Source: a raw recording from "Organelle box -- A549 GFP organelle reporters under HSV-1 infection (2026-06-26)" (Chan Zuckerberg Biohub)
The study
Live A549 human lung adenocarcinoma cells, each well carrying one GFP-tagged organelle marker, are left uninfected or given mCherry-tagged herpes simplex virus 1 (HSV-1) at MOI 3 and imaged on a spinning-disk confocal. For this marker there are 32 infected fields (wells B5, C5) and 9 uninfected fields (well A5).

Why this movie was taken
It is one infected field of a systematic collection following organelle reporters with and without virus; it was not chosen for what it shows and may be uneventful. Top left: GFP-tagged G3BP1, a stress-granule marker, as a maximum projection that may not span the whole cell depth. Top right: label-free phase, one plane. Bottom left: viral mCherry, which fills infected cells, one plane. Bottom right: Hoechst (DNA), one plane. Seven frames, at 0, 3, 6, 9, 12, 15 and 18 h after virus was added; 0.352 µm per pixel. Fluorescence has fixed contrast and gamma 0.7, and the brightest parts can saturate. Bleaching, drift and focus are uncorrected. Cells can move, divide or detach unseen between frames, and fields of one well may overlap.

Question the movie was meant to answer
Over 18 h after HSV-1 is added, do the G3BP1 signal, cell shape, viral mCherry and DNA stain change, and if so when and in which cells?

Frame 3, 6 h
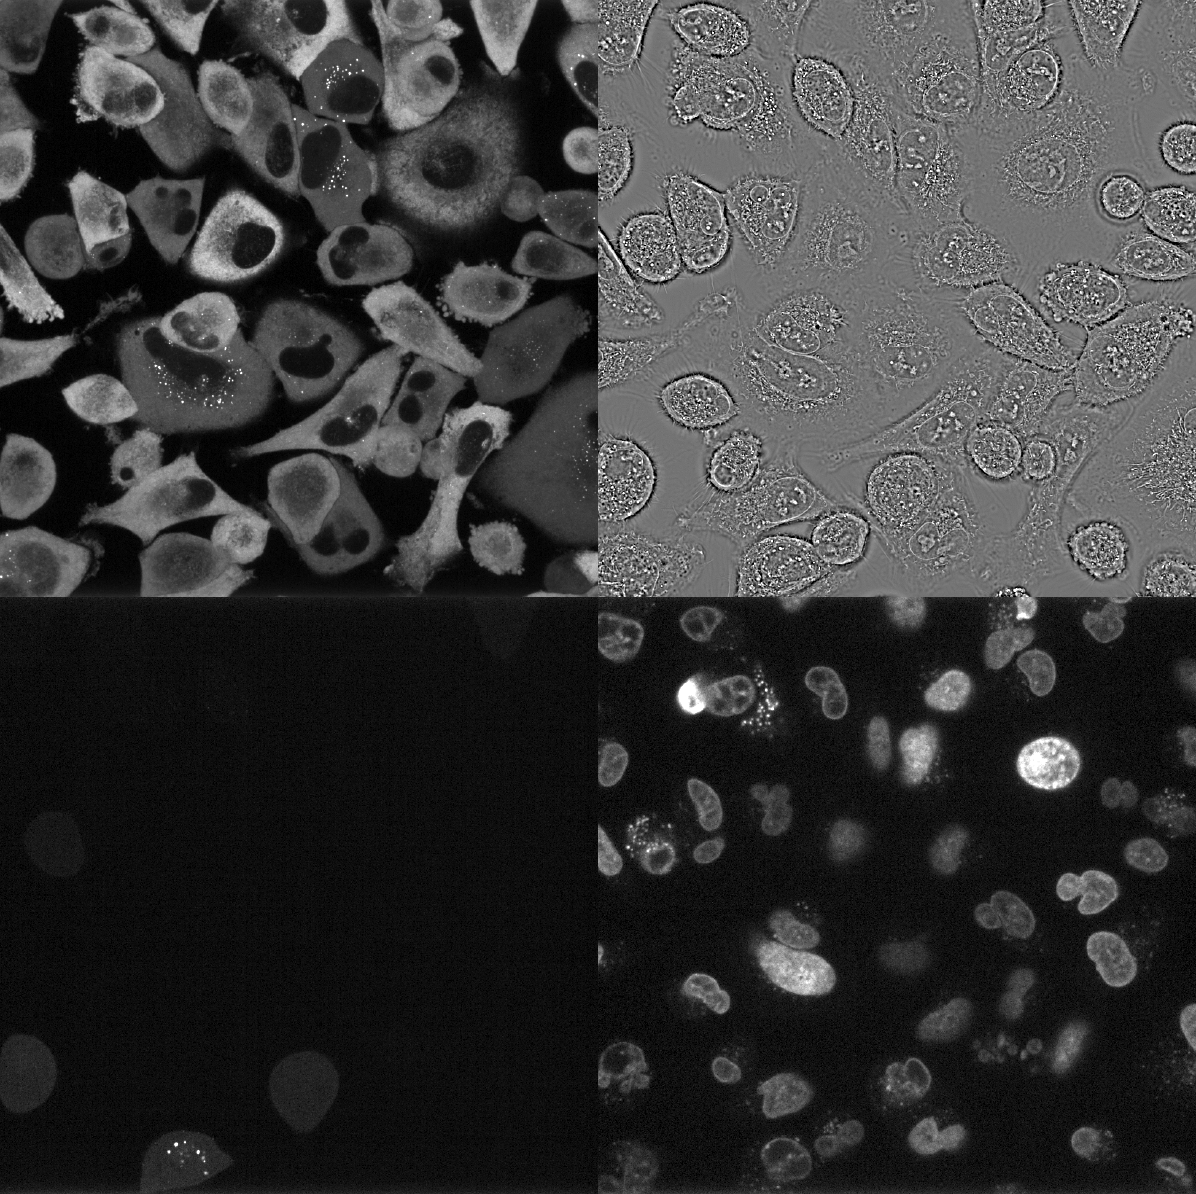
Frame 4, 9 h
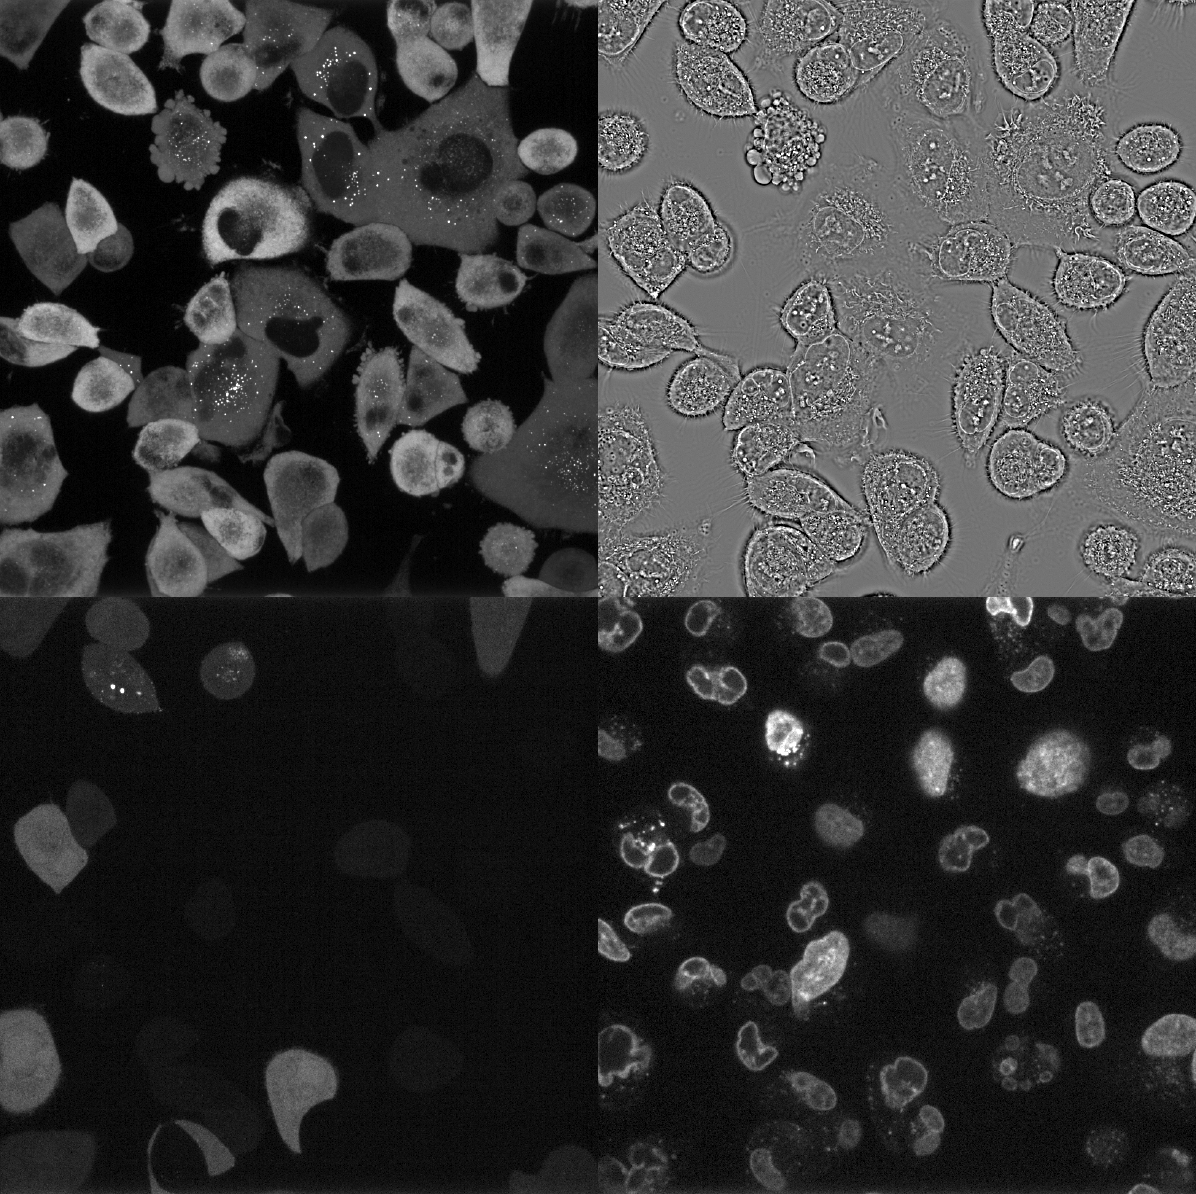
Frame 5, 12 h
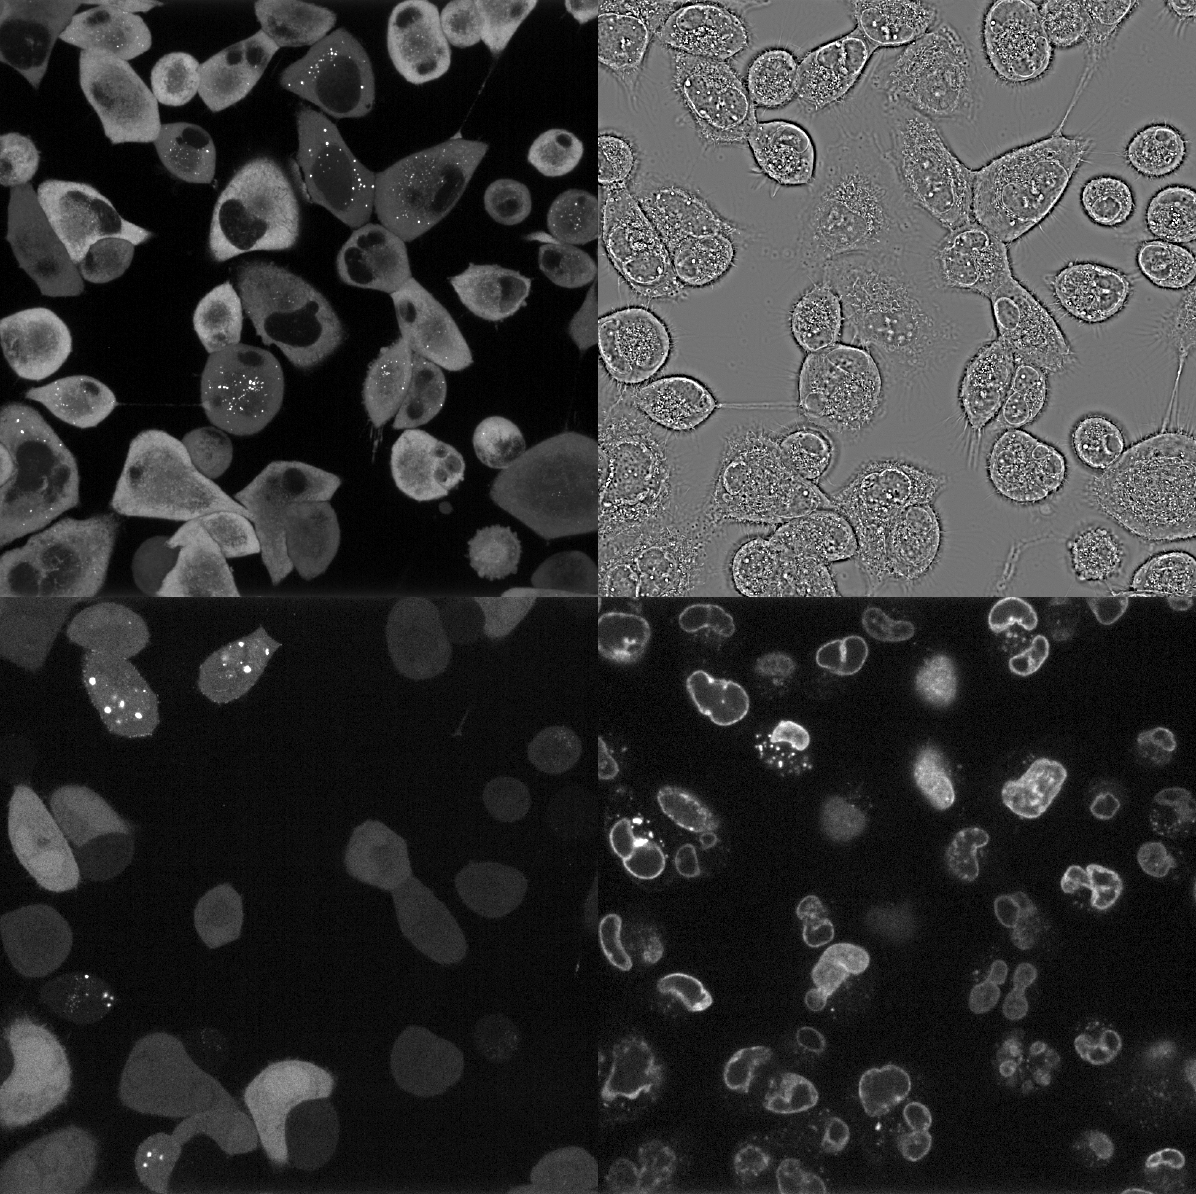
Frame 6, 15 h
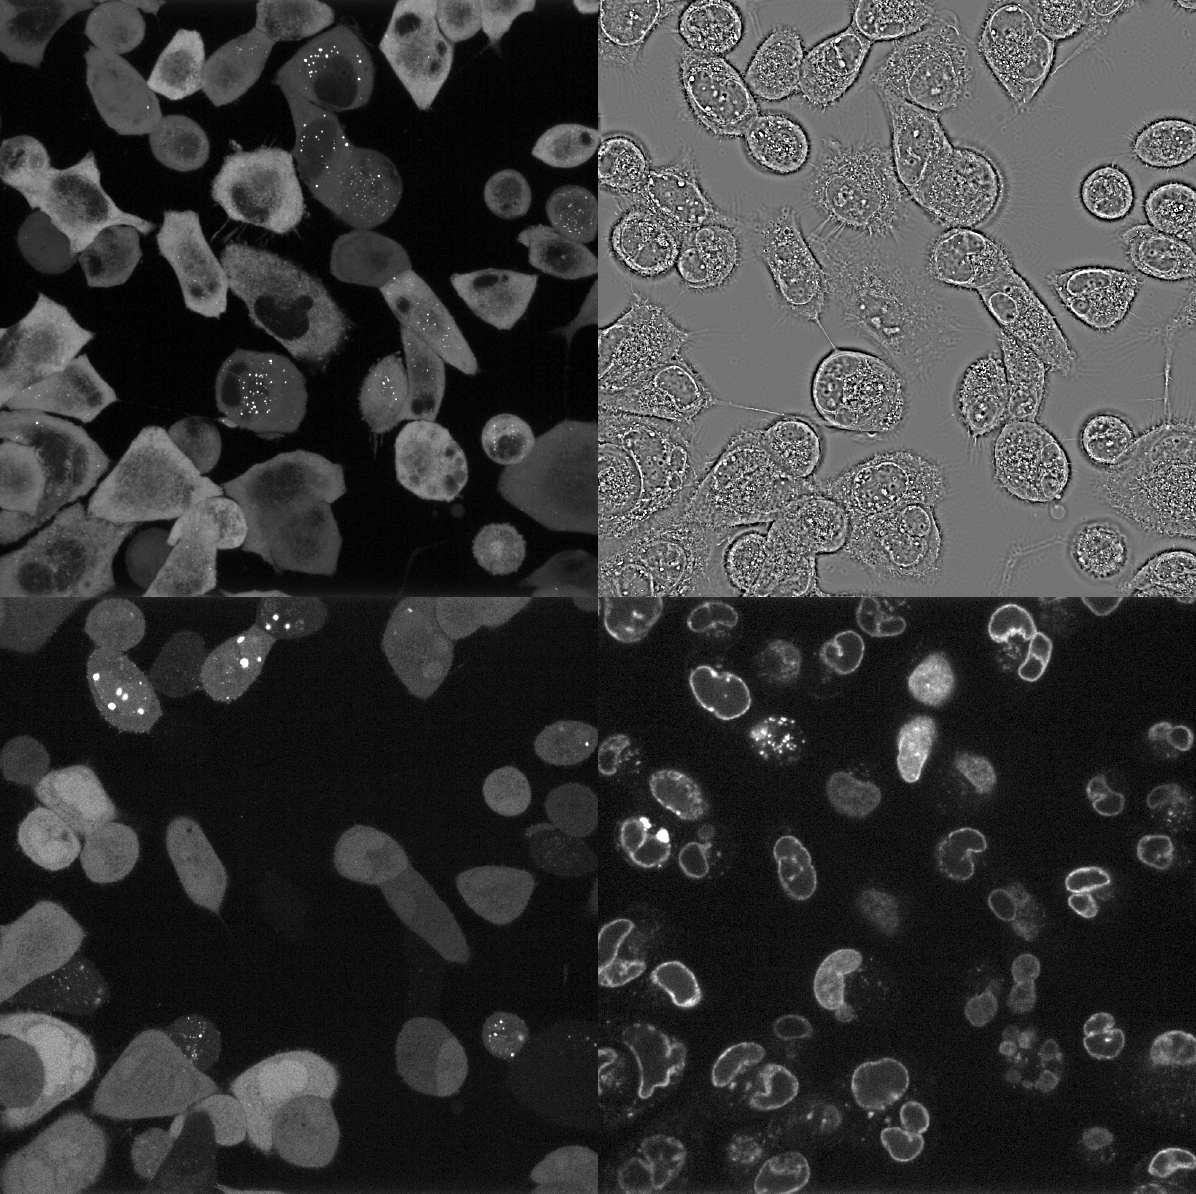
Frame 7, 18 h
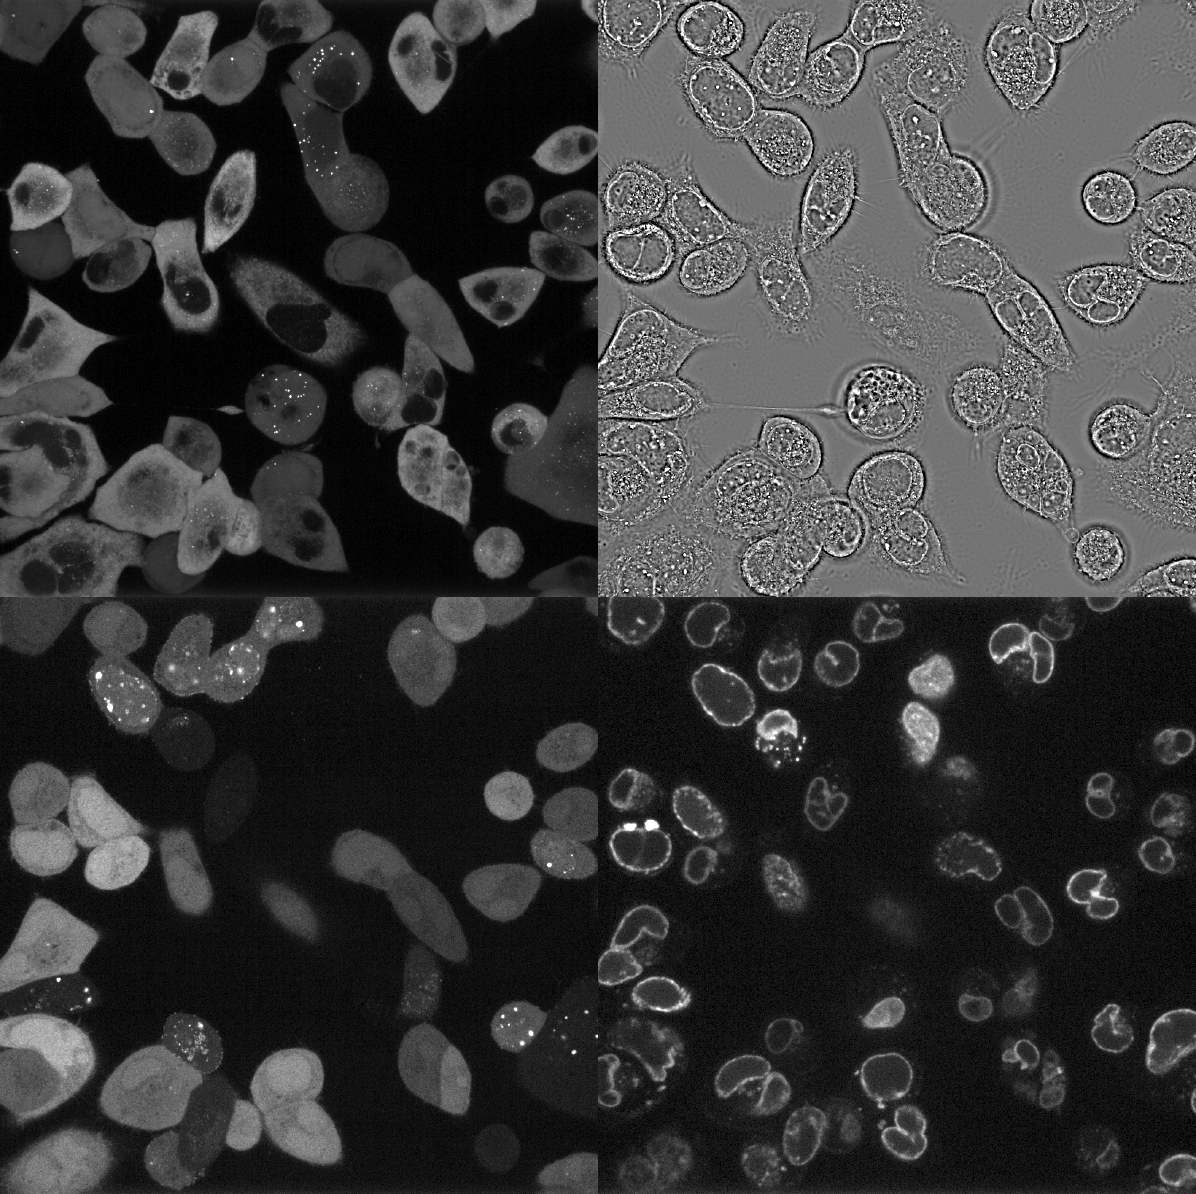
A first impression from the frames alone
G3BP1 loses its nuclear exclusion late in infection. Frames: in some infected cells at 15-18 h cytoplasmic G3BP1 dims and the nuclear interior reaches the cytoplasmic level, with a darker line following the chromatin rim. That line is hard to explain by overlying cytoplasm alone. Other mCherry-positive cells still exclude G3BP1. Knowledge: HSV-1 can impair nuclear pores and the envelope late. Inference: barrier failure, changed transport, or release of a smaller GFP fragment could admit signal; nuclear entry may give G3BP1 access to viral transcripts.

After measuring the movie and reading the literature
Stress-granule protein floods some infected nuclei late
In eight herpes-infected lung cells followed by hand, a stress-granule protein normally kept out of the nucleus rose two- to six-fold inside it between two images 3 hours apart, late in infection; most infected nuclei still kept it out, and why some fill was not tested.

What is missing comes first: nothing here separates barrier failure from viral capture or from release of a GFP fragment, because the movies give one GFP maximum projection and no barrier reporter, z-section or blot.

What is seen is solid for a small set. Uninfected A549 nuclei are dark holes in the G3BP1 signal, with median nuclear/cytoplasmic GFP of 0.09-0.18 for 18 h. In 8 of 8 infected cells picked by eye as fillers, across four movies and two wells, the darkest spot in the nucleus brightened 2.4-5.6 fold in one 3 h interval. Four have usable ratio tracks. Three go from 0.10-0.24 to 0.84-1.02 in one interval, one of them with an edge-placed cytoplasm disc at 12 h. The named cell rises from 0.12 to 0.61 and then 0.82. Another nucleus is only partly filled at 18 h. So the change is often steep but not always a switch.

Could the projection produce it? For many cells, yes. Infected cells round up and overlying cytoplasm raises the apparent nuclear signal by 6-9 h, and the uninfected movies contain too few rounded cells to control for this. The best counter-case is a B5_1 cell with two sharply dark nuclei at 12 and 15 h that at 18 h are as bright as the cytoplasm and separated from it by a dark rim (0.14 against about 0.25). A layer of cytoplasm above would have hidden that rim. Other cells show it faintly or not at all: 20 of 31 filled cell-frames dip, 11 do not.

Cytoplasmic dimming, expected from dilution, is firm in two cells (to about 0.5 and 0.66; 1 of 90 dark-nucleus neighbour pairs drops to 0.70 or below). It depends on disc position in the named cell and is untestable in five. Filled cells are not consistently dimmer as a group.

By an imperfect rule 15 of 97 ringed nuclei are filled at 18 h and 63 still hold a void. That argues against capture by an immediate-early protein as a sufficient cause, but does not exclude it. PMC11998503 already reports G3BP1 in HSV-1-infected nuclei with ICP0/ICP4 and proposes capture. PMC6584977 shows impaired pores by electron microscopy. I put barrier weakening at about 0.5. What is left as new is the live single-cell course from exclusion to filling in a minority of cells. The archive's 3D stacks and other GFP markers are the next test.

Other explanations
1. Overlying cytoplasm in the maximum projection: explains much of the 6-9 h rise and many intermediate nuclei. Poor for B5_1 x300, with sharp nuclear outlines and rim; not strictly excluded for cells without a clear rim such as B5_7 x412. About 0.1 for the hand-followed set, higher for the automated counts.

2. Capture or retention by viral ICP4/ICP0 or RNA (PMC11998503): for, HSV-1 nuclear G3BP1 reported at 12 hpi. Against, 63 of 97 ringed nuclei hold a void at 18 h, the end point is near 1, no compartment pattern. No viral protein was imaged, so not excluded. About 0.17.

3. Release of a smaller GFP fragment, or degradation plus entry: consistent with the two firm dimming cases; no blot. About 0.15.

4. General pore damage in dying cells: cells keep fluorescence; no death marker. About 0.05.

5. Mitosis, bleaching, drift or saturation: ringed interphase-like nuclei, GFP unsaturated at 15-18 h, dark-nucleus neighbours at a median 0.93. About 0.03.

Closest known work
Nearest: PMC11998503 (opened; text and captions). Pseudorabies IE180 takes G3BP1/2 into the nucleus, and G3BP1 co-localises with ICP0/ICP4 in nuclei of HSV-1-infected Vero E6 cells at 12 hpi (its Fig. 2D). Same: nuclear G3BP1 in HSV-1 infection. Different: fixed staining, read as capture. Left as new here: live tracking of single cells from exclusion to filling, with most infected nuclei still excluding it.

PMC6584977 (opened): dilated or impaired nuclear pores and envelope in HSV-1-infected Vero cells by electron microscopy, Us3-dependent. Same: an envelope defect that could pass large proteins. Different: about capsids and structure, no live leak.

PMC9327678 (opened at passages): PABPC1 becomes nuclear in HSV-1 infection through vhs; different protein and route.

PMC13431489, PMC3814595 and PMC6107581, opened at passages: no live late leak of a cytosolic protein in the passages found. PMC6080407: abstract only.

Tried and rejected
Raw nucleus/cytoplasm ratio as readout: rises at 6-9 h with rounding. Automatic rim-dip threshold alone: noisy, picks overlapping cells. Hand discs in checks: several main-movie discs lay off the cell and are withdrawn, as is the B5_7 x398 ratio (1.24 to 1.10), whose nuclear disc missed the dark patch. A check repeats the measurement with mCherry as an on-cell check; several cytoplasm discs still missed, so only 4 of 8 ratio tracks are used. Viral mCherry as predictor: at 18 h filled 0.23-0.29, void 0.17-0.20 in three movies, but at 12 h filled ones were lower (0.024-0.045 against 0.09-0.13): no consistent link.

